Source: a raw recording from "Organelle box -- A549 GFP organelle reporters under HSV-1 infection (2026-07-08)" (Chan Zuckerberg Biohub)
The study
Live A549 human lung adenocarcinoma cells, each well carrying one GFP-tagged organelle marker, were left uninfected or infected with mCherry-tagged herpes simplex virus 1 (HSV-1) at MOI 3 and imaged on a spinning-disk confocal.

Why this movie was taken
It is one of 18 uninfected control fields (wells A1, D1) for this marker, for comparison with 32 infected fields (wells B1, C1). Nobody chose it for what it shows, so it may be uneventful. Top left: GFP-SEC61B (endoplasmic reticulum), maximum projection that may not span the full cell depth. Top right: label-free phase, one plane. Bottom left: the viral mCherry channel, one plane; this well received no virus. Bottom right: Hoechst (DNA), one plane. There are 7 frames, at 0, 3, 6, 9, 12, 15 and 18 h after virus was added to the infected wells; cells can move, divide or detach unseen between frames. Scale 0.351 µm per pixel. Fluorescence is reduced in size, with fixed contrast and gamma 0.7; the brightest parts can saturate. Bleaching, drift and focus are not corrected. Fields of one well may overlap and are not independent replicates.

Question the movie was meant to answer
Over 18 h without virus, what happens to the cells' number, shape, nuclei and ER signal, and does any signal appear in the mCherry channel?

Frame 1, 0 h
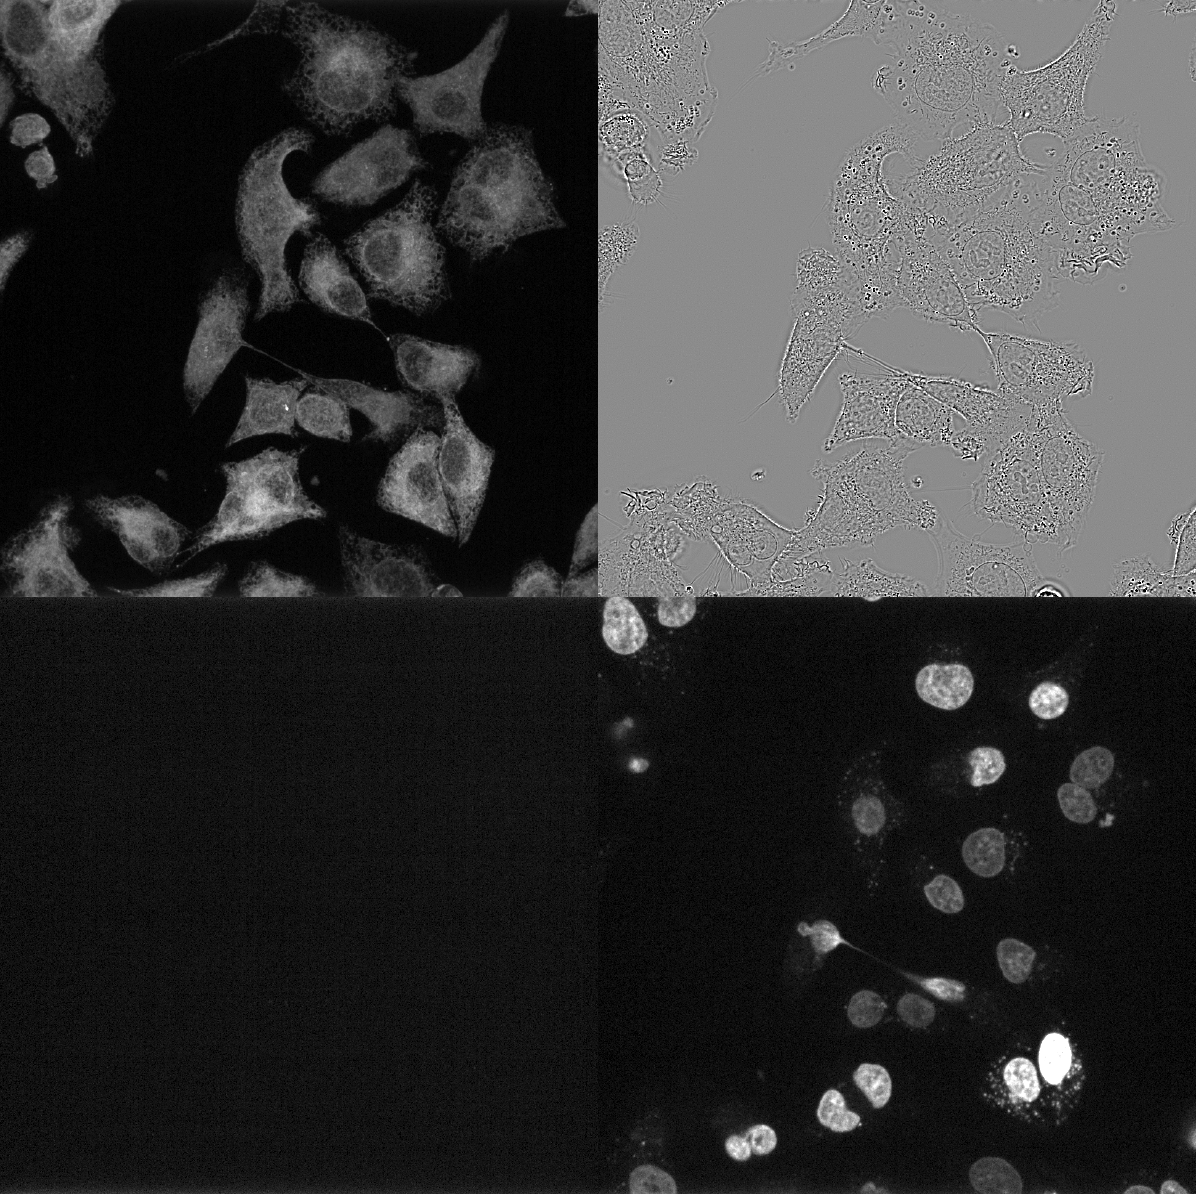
These A549 cells are an adherent, migratory and proliferating lung cancer line, here making the ER membrane protein SEC61B fused to GFP. SEC61B belongs to the translocon, through which new secretory and membrane proteins enter the ER, so the marker outlines the nuclear envelope, the dense perinuclear ER and the peripheral tubules. In infected wells HSV-1 would take over the nucleus and load this membrane system with viral glycoproteins; this well shows what the cells do without virus.

At the start the cells are mostly spread and subconfluent, covering about 40% of the field in a loose island with open substrate around it. The ER looks intact, with dark nuclei rimmed by envelope signal and a lacy network toward the edges of flatter cells. The mCherry channel holds only background.

Some cells carry the marks of faulty division. Two stay joined by a thin thread that carries Hoechst signal between tapered nuclei about 46 µm apart, a chromatin bridge probably left by a division in which chromosomes failed to separate; one of these nuclei also bears a round knob. Some cells appear to have two nuclei, fitting failed cytokinesis. Two small rounded cells touch near the upper left, with compact DNA and fine fibres in phase tethering at least one to the substrate. They are probably sisters just out of mitosis, though blebbing on one leaves early death possible. Hoechst brightness varies widely, and cytoplasmic specks around some nuclei may be dye in lysosomes or mitochondrial DNA.

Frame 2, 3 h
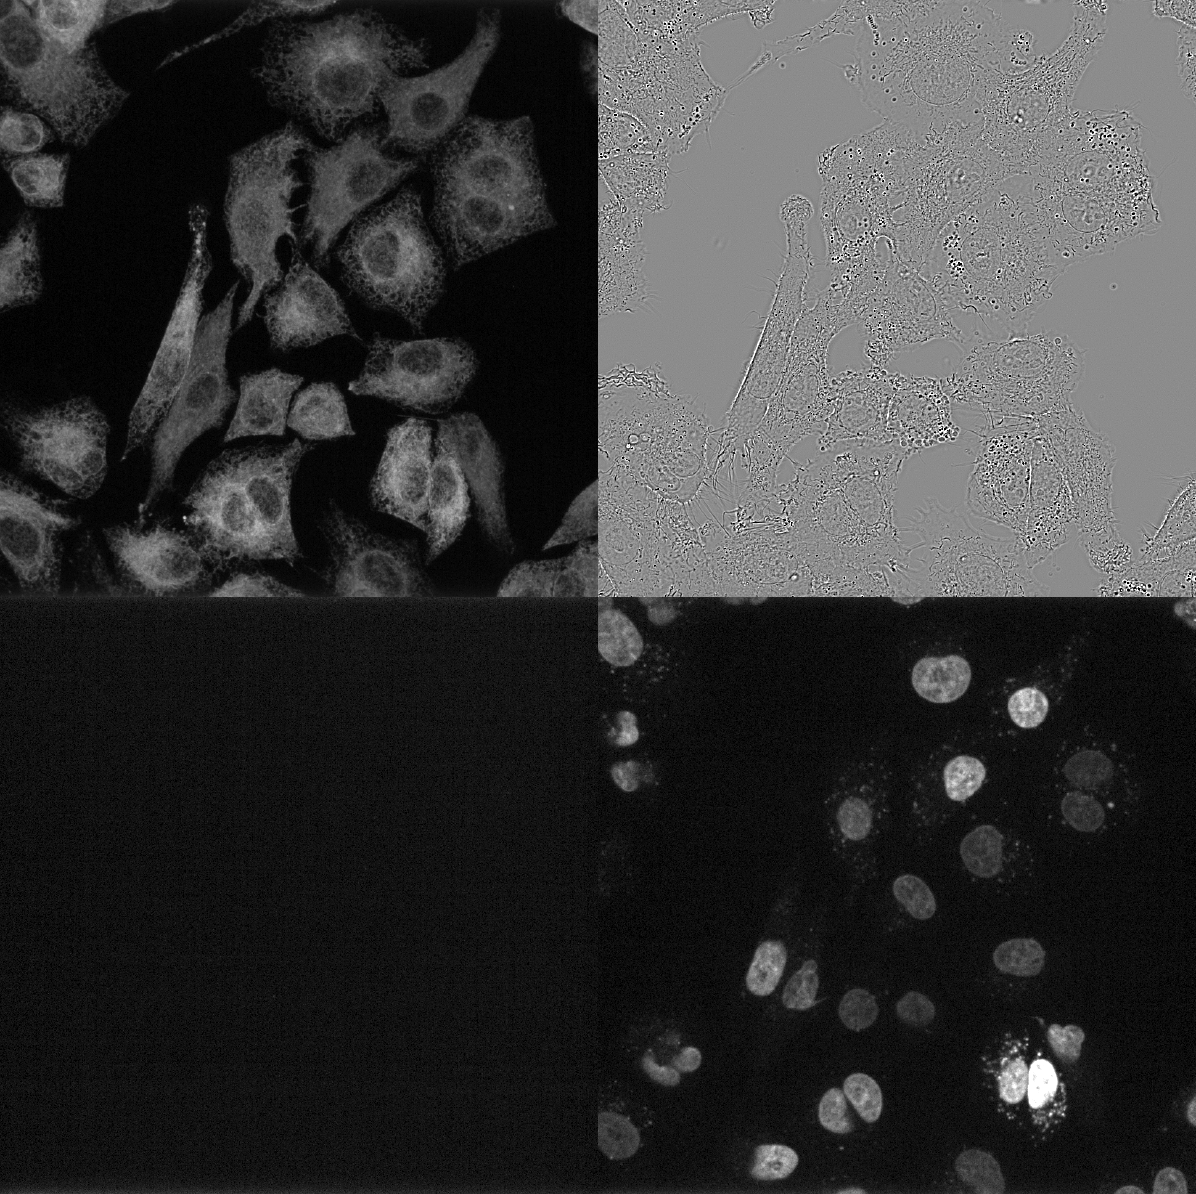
The cells keep migrating and spreading, now covering about half the field, and the chromatin bridge has broken. Neither nucleus is joined to the other, but each partner keeps a stub of the bridge. One lies beside an elongated neighbour, its nucleus still bearing its knob and drawn out on one side into a short spike of Hoechst signal. The other has moved beside the close pair at lower right, where a lobed nucleus trails a curved Hoechst thread, and a thin ER strand runs on from that cell. Opposing traction probably snapped the bridge, though three hours between frames hides the moment; in other human cells, actomyosin force is needed to break such bridges, and the stubs are damaged further at the next mitosis (PMC7347108).

Two small, angular cells with envelope-rimmed nuclei now lie where the two rounded cells stood at upper left, fitting daughters flattening after mitosis as their nuclei re-expand.

Several other cells flatten too, so their ER opens into a clearer lacy network around sharply outlined nuclei. The crescent-shaped cell extends ER-containing fingers toward its neighbour. The mCherry channel stays at background.

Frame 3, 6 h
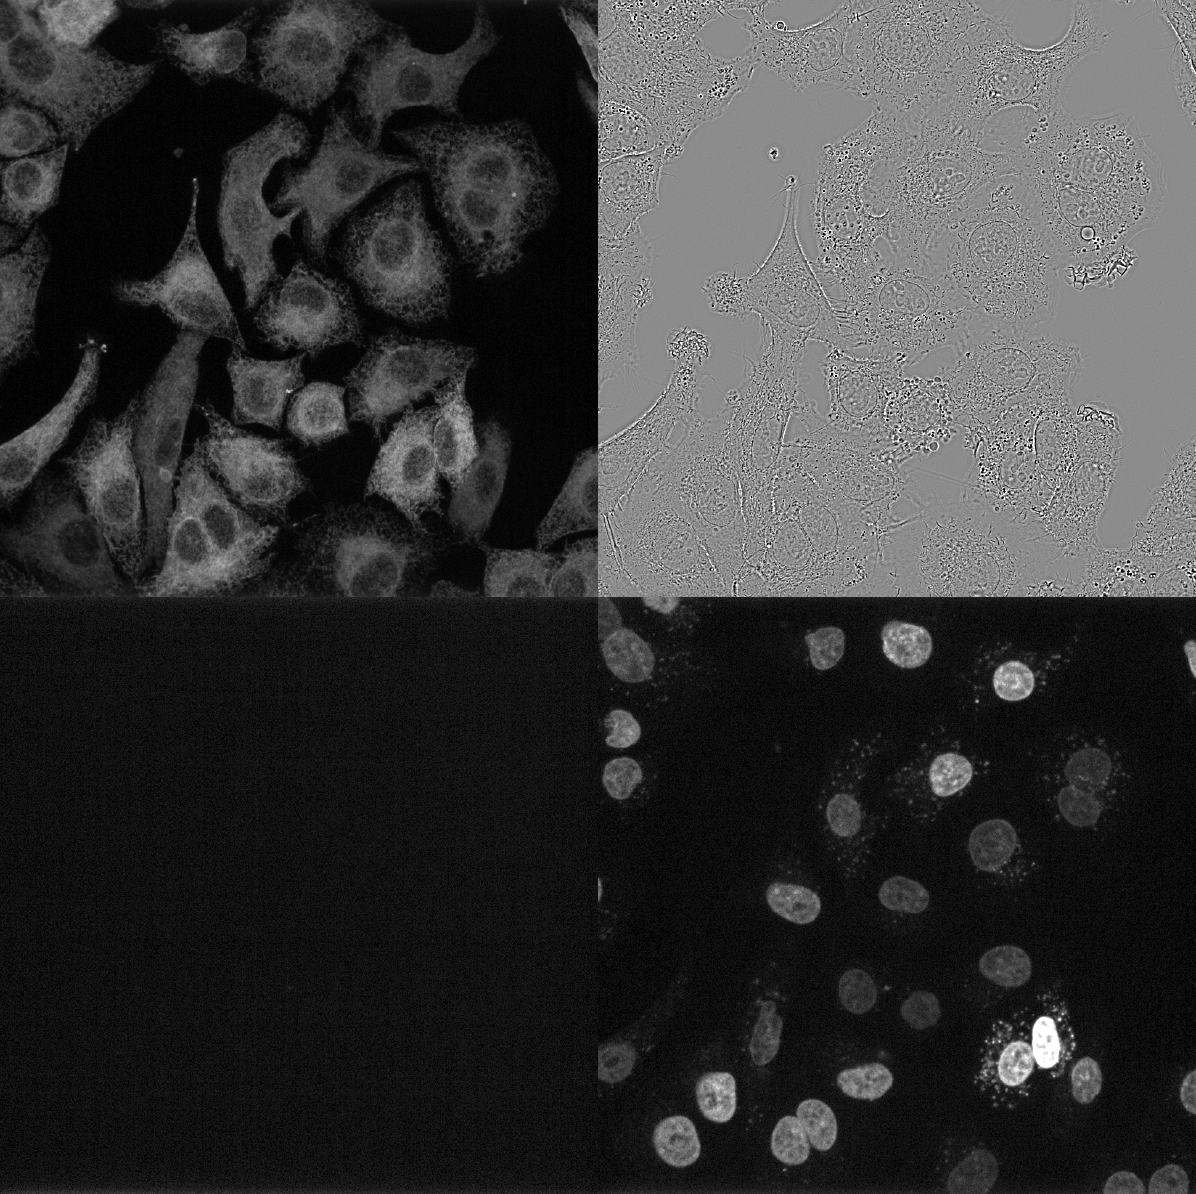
The cells are remodelling their shape as they crawl, and they now cover about 60% of the field. The spindle-shaped cell beside the pointed nucleus has shortened its body into a triangle and moved its nucleus about 25 µm. It keeps a thin process along its old axis while a new arm with a ruffled tip reaches into open substrate, probably actin-driven exploration of a new direction. At the top edge, a cell body with its nucleus now lies where only a thin process was seen, so at least some of the gain in cells is immigration.

The likely daughters at left have spread further, with larger nuclei and opened ER, which strengthens the mitosis reading. The lobed nucleus at lower right, one of the former bridge partners, is now a smooth oval, so its shape was probably a passing deformation, while the other partner's pointed nucleus stays stretched and knobbed. The multilobed nucleus seen at lower left at 3 h cannot be traced through the crowd there. The paired nuclei at upper right still share one ER network. No mitotic figure or mCherry signal is seen.

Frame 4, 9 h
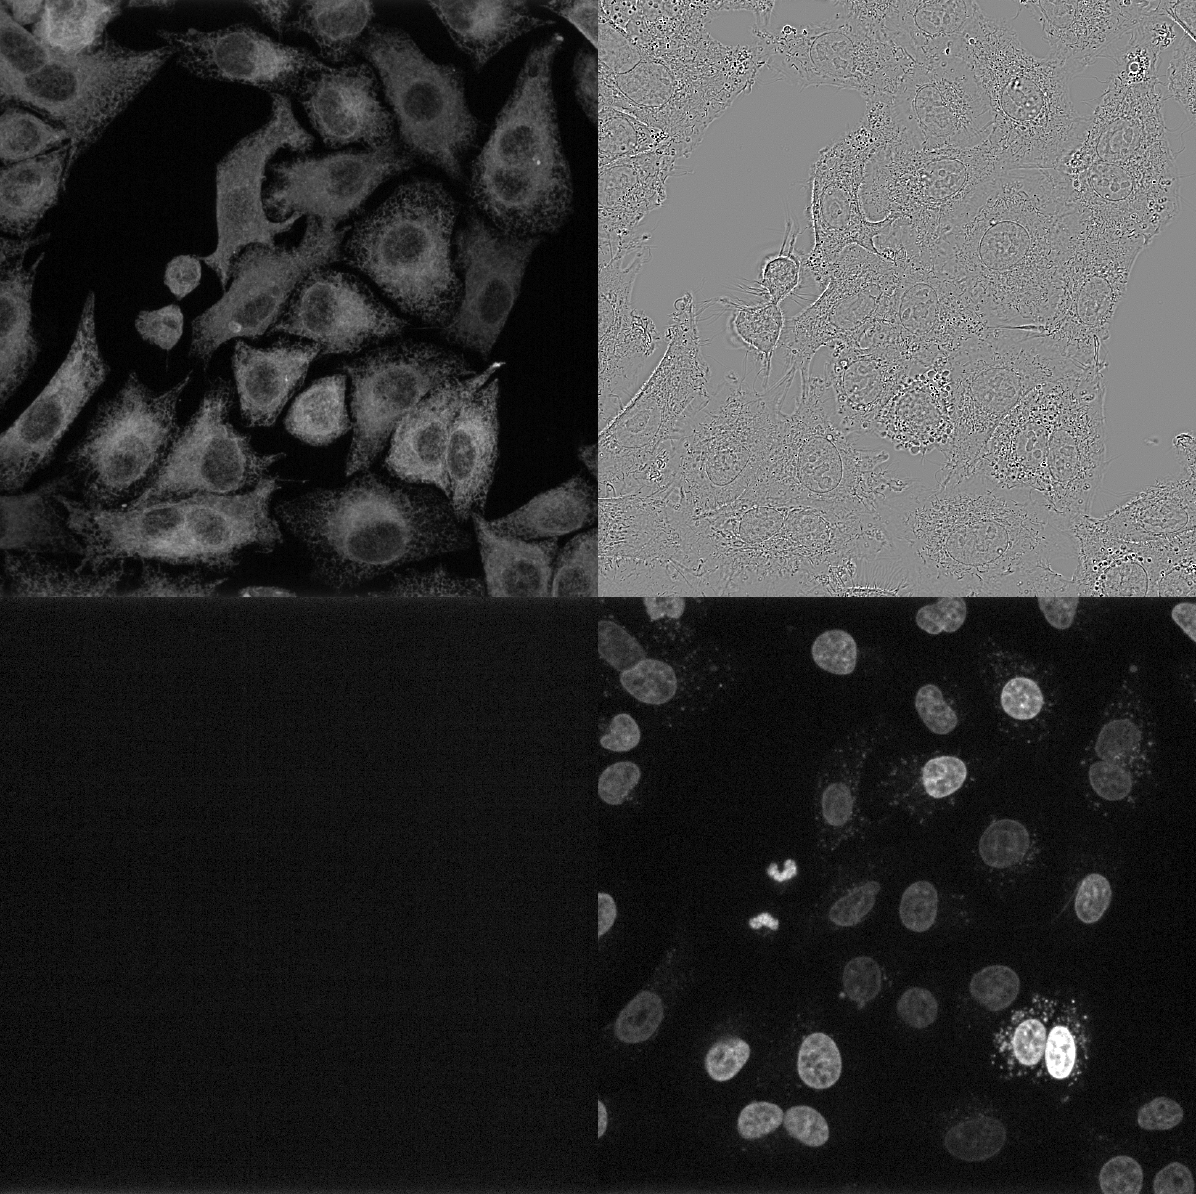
The culture is actively proliferating: the triangular cell that was exploring open substrate at 6 h has almost certainly rounded up and divided. Two small round cells now lie where it stood, each holding compact, curved chromatin about 19 µm from the other, which fits telophase with cytokinesis nearly complete. Thin fibres radiating from them in phase are probably retraction fibres, anchoring the daughters to the mother's former footprint. The paired arrangement and intact ER argue against apoptosis. Whether the ER has begun rebuilding nuclear envelopes cannot be resolved.

A second division probably ran its whole course between frames near the top edge. The large flat cell with a big, bright nucleus is gone, and two smaller cells stand there with similar bean-shaped nuclei, each with roughly 40% of its Hoechst signal. At least one other cell enters at the top edge, so division and immigration both add cells.

The former bridge partner with the pointed nucleus has crawled about 55 µm into the island, recognisable by the bright ER spot beside its nucleus, now a tapered oval. The dim cell from beside the close pair at lower right has probably moved about 64 µm up the island's right edge. A thin Hoechst thread about 15 µm long still trails from its nucleus, which marks it as the other bridge partner. Both binucleate cells keep two nuclei as they reshape and spread. The mCherry channel stays at background.

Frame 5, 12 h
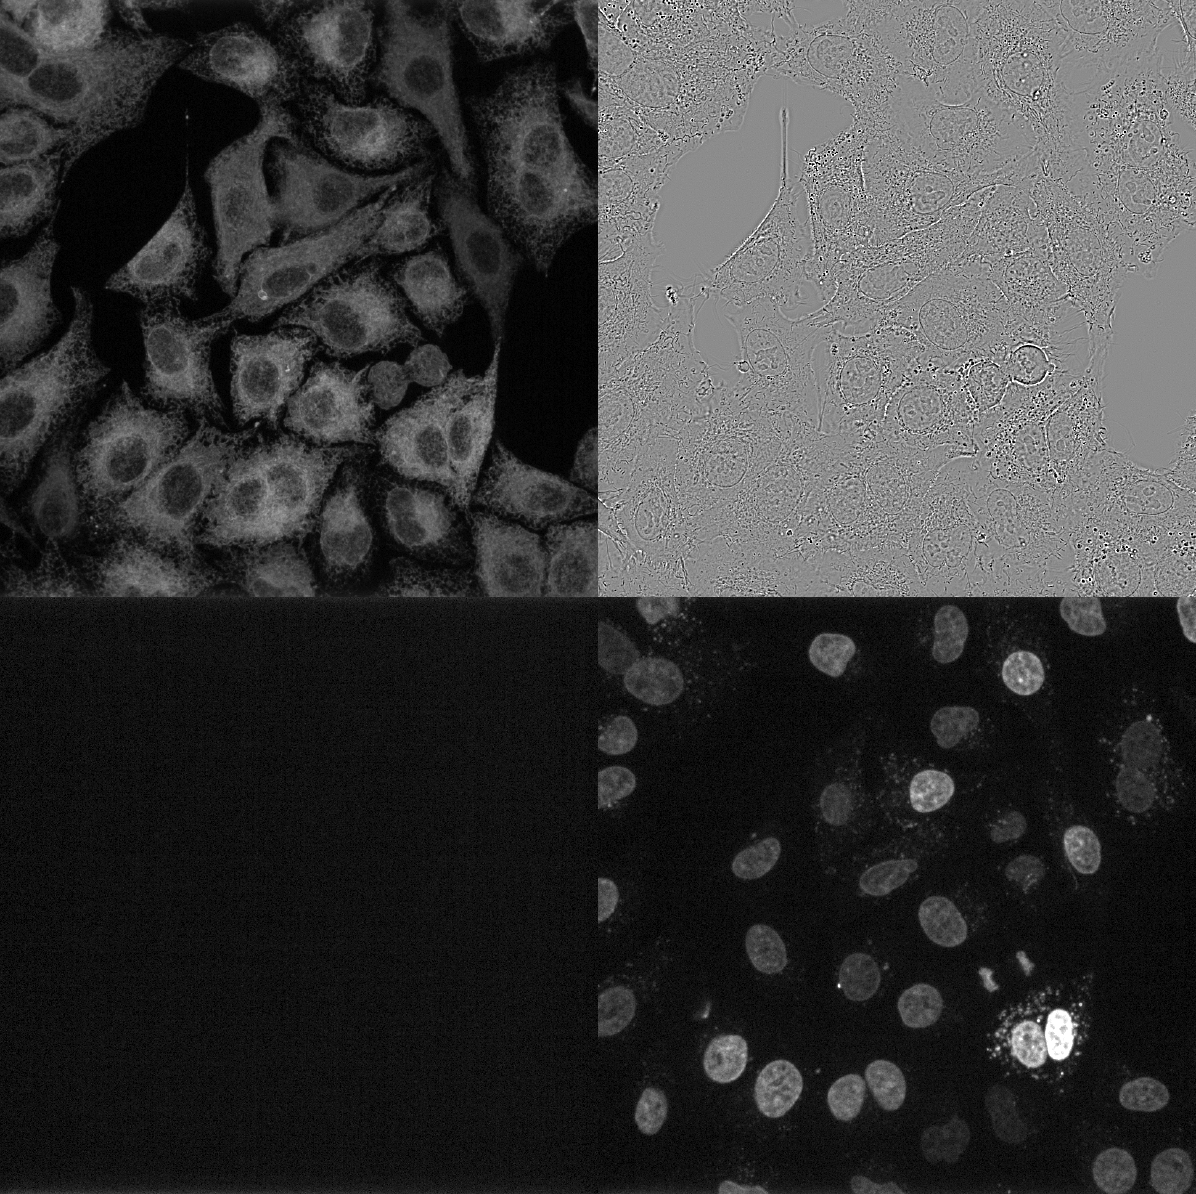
The culture keeps dividing: one cell is in cytokinesis and two other divisions probably ran start to finish since 9 h. The dividing cell, next to the close pair at lower right, has become two round bodies joined at a narrow neck, with compact chromatin plates about 14 µm apart, as in late anaphase or telophase. Two large flat cells, one in the upper centre of the island and one at the bottom, are each replaced by two smaller cells with similarly dim, irregular nuclei, probably sisters still rebuilding interphase shape.

The telophase pair from 9 h supports that reading. Its daughters now have smooth oval nuclei about 32 µm apart, rimmed by envelope and surrounded by lacy ER, so nuclear and ER architecture recovered within 3 h. One trails a long thin process across the shrinking gap.

The bright rounded cell in the island's centre has flattened without dividing. The bridge partner at the island's right edge still trails its Hoechst thread. Both binucleate cells persist, and the mCherry channel stays at background.

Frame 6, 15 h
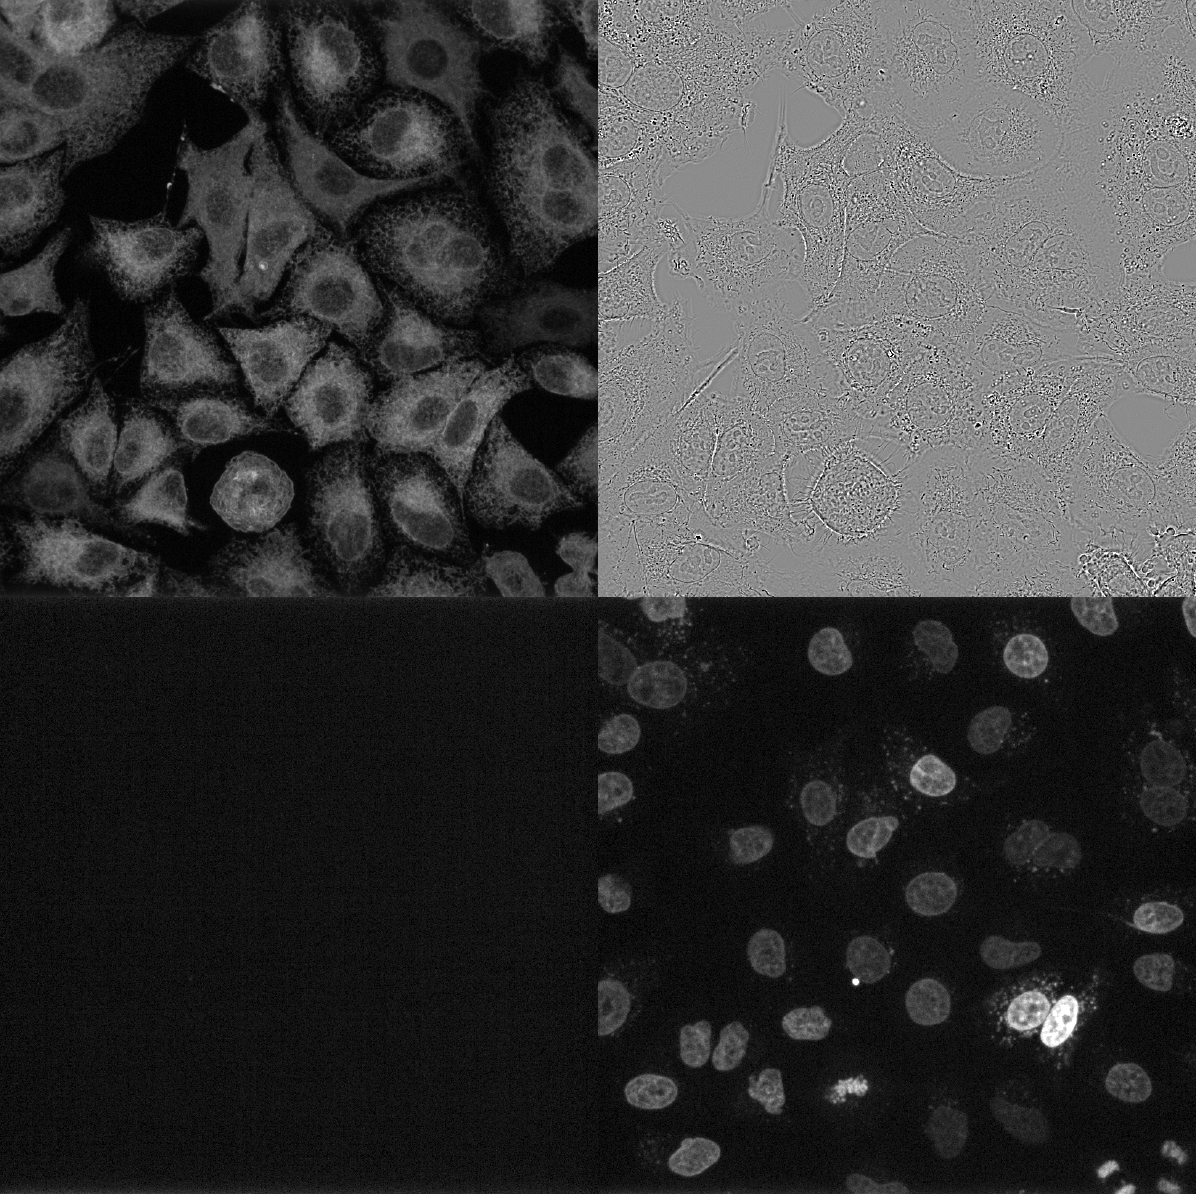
More cells are caught in mitosis than in any earlier frame, three among more than forty. At the lower right corner, two neighbours each hold a pair of compact chromatin masses, as in anaphase or telophase, so they divided nearly together and may be sisters. The lower central binucleate cell has probably entered mitosis. In its place stands a round cell about 28 µm across, with a single ragged chromosome plate and ER wrapped through the cytoplasm with no nuclear rims. This suggests both chromosome sets have joined one metaphase, which would give polyploid daughters or a multipolar split. Just left of it, two cells are replaced by four smaller ones with irregular nuclei, probably two completed divisions.

One division apparently failed. Where two upper-central cells looked like sisters at 12 h, one large flat cell now holds two nuclei in shared ER, so they had probably not fully separated and the furrow regressed, though overlap in projection is possible. That is one way binucleate cells could arise here. The telophase daughters have probably spread apart. The bridge partner at the right edge trails a Hoechst thread, now drawn out to roughly 30 µm, so the broken DNA has persisted for at least 12 h. The mCherry channel stays at background.

